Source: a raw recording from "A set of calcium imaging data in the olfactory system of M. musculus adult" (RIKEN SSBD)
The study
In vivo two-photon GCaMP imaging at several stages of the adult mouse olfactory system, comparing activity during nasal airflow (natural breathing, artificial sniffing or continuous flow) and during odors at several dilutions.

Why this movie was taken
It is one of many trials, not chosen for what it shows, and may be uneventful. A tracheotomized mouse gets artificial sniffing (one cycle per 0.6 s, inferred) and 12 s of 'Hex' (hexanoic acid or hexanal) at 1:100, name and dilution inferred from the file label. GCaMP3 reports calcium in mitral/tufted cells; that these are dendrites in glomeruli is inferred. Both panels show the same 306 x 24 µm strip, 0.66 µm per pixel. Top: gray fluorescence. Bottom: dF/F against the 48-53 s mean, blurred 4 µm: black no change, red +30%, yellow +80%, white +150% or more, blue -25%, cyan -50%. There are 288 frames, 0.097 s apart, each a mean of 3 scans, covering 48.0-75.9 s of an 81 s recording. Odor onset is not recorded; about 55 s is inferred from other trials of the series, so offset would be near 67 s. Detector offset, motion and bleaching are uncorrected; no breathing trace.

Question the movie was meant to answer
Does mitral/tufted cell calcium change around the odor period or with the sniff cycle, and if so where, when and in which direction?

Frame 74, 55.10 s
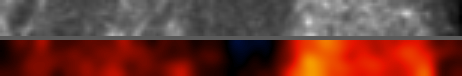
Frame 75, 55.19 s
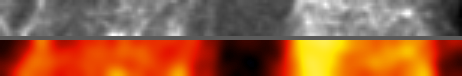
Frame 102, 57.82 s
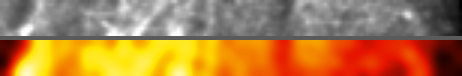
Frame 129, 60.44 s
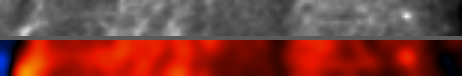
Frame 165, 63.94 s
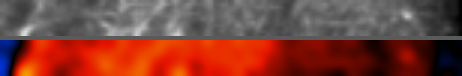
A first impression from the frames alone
One probable glomerulus changes its odor gain several-fold between sniffs while its neighbours respond steadily. Seen: gap crests reach about 61% at 58.4 s, about 25-30% at 59.6-61.4 s, about 40% at 62.6-63.9 s and near 50% at 65.5 s, then only about 14-15% in the last two sniffs. The flanking tufts keep pulsing throughout, and at 66.66 s both flanks are strongly active while the gap is nearly dark. Known: sensory release can adapt or facilitate across sniffs differently in each glomerulus. Earlier notes say the weak spells fall at other times in repeats, so a fixed odor-delivery profile is a poor explanation. Inference: sensory drive near threshold, waxing and waning inhibition, or a free-running slow state of this glomerulus. The highs near 58.4 and 65.5 s hint at a slow cycle, but two highs cannot establish one. In a tracheotomized mouse the animal's own breathing is separate from nasal flow, so a beat between breathing and artificial sniff is also possible.

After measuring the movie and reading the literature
One patch answers equal sniffs unevenly
In four of four odor trials from one field of view, one small patch of a mouse's smell centre (probably a single glomerulus) gave strong and weak responses to equally timed artificial sniffs, with about two to five times the relative variation of the patches beside it; why is not known.

What cannot be tested comes first. There is no sensory-axon signal, breathing record, odor trace, drug or other odor, so the cause is open. All four trials are from one field, presumably one mouse, and concern one band.

Within those limits, the band between two bright tufts is unusually uneven. In this movie its crest goes from 1.18 to about 0.5, back to 0.96, and down to 0.28. At 66.66 s it stands at 0.26 while the flanks are at 0.60 and 0.77. In 4 of 4 movies the relative variation of its sniff-locked amplitude is 0.33-0.46, against 0.08-0.19 in size-matched neighbours. The excess remains with curved detrending, and after the first five seconds of odor. Both halves of the band rise and fall together (r 0.83-0.98), so a single glomerulus is the natural, though inferred, reading.

Several measurements narrow this. The band's low mean contributes: for whole crests its absolute variation is not the largest in 2 of 4 movies. Image shift and focus measures explain more of its residual than chance in 2 of 4 movies, although removing them leaves a variation of 0.32-0.54. The fast and slow parts also behave differently. Sniff amplitude is neither locked across repeats nor related on average to the neighbours. The slow pedestal does follow the left tuft (r 0.51) and partly repeats between trials (r 0.34), mostly through early build-up and adaptation, since this fades after 60 s. 'Neighbours respond steadily' is therefore right for sniff amplitude only, and 'different times in repeats' applies to amplitude and to the later part of the odor.

The slow cycle is not supported. Inhibition from the right flank is undecided: one analysis gives a negative relation in 4 of 4 movies, others none. The band peaks last in 4 of 4 movies, which fits marginal drive, but its pre-odor sniff modulation is not weak, and private pre-odor events are clear in only one movie.

Processing could change sizes, not create the pattern: three-scan averaging, smoothing, projection to 8 bits and the 48-76 s excerpt apply equally to all regions. Smoothing may raise half-to-half agreement, and hidden axial movement remains possible. Raw files were not available.

The nearest paper opened, PMC8059884, shows glomerulus-specific adaptation and facilitation over inhalations. What may be new is irregular single-sniff amplitude in one unit at fixed sniffing. The likely source paper could not be read.

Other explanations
1. Waxing and waning inhibition, including from the flanks. For: the gap fires last; with quadratic detrending gap pedestal is negatively related to R1 in 4/4 movies (-0.07, -0.76, -0.50, -0.13; mean -0.36, p 0.01). Against: not seen after 60 s (mean -0.12, p 0.44), nor for sniff amplitude (mean -0.02, p 0.89), nor with linear detrending (mean 0.01). One positive among many tests; not excluded. About 0.25.
2. Threshold amplification of small concentration or airflow changes. For: pedestal covariation with L. Against: sniff amplitude not shared with L or R1, not time-locked. No odor trace. About 0.1.
3. Breathing beat. Not measurable. Against: no periodic amplitude series, no consistent shift peak, but that measure is weak. An irregular or motion-coupled breath remains possible. About 0.08.
4. Free-running slow state or cycle. Amplitude order is indistinguishable from shuffled. Against my simpler statement: pedestal and crest have lag-1 correlation above shuffle (0.36 and 0.28), but so do the flanks (0.32-0.54); fit windows span a full cycle. A persistent slow state is possible; a repeated cycle is not shown. About 0.05.
5. Motion or focus. Explains more residual than chance in 2/4 movies, but CV survives regression in 4/4. Axial movement is not directly measured. About 0.07 as the main cause.
6. Phase lag at flank-crest frames adds to the dark look; the gap's own crest is low as well.

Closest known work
Nearest opened: PMC8059884, glutamate onto mitral/tufted tufts shows adapting, facilitating or suppressive patterns over successive inhalations, differing between glomeruli, including a facilitating hexanoic acid case. Same: glomerulus-specific dynamics across inhalations. Left as new: high sniff-to-sniff amplitude variability of one band, not locked across repeats, at fixed sniffing. Those papers were read in passages only.
PMC8578712 (opened): blockers change adaptation or facilitation across inhalations; not single-sniff variability.
PMC3610170 (opened): awake irregularity predicted from sniff timing; here sniffing is regular.
PMC13116878 (opened): glomeruli as functional units with ongoing fluctuations in awake mice; basal activity only.
PMC6597857 (opened): latency diversity under artificial inhalation; passages read report inhalation averages.
PMC8127944 (opened): glomeruli under fluctuating plumes; the stimulus varies.
PMC6605286 (not openable): title known only, from a reference list.

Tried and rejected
Fixed time course: rejected for sniff amplitude (r 0.08, p 0.23), not for the slow part (pedestal r 0.34, p 0.011; crest r 0.30, p 0.016), which loses significance with quadratic detrending or after 60 s.
Independence from L: holds for amplitude, fails for pedestal (r 0.51, p 0.001; quadratic 0.31, p 0.039; after 60 s -0.03).
Flank inhibition: mixed.
Slow cycle: no repeat period in amplitude; slow persistence exists in gap and flanks alike.
Motion/focus: partial contribution in 2/4 movies, not sufficient.
Spatial seed map: sharp in 16, 18 and 20; in movie 17 residual correlations of about ±0.6 also occur elsewhere.
Patch size, noise, frame sampling, early build-up: do not remove the CV excess.

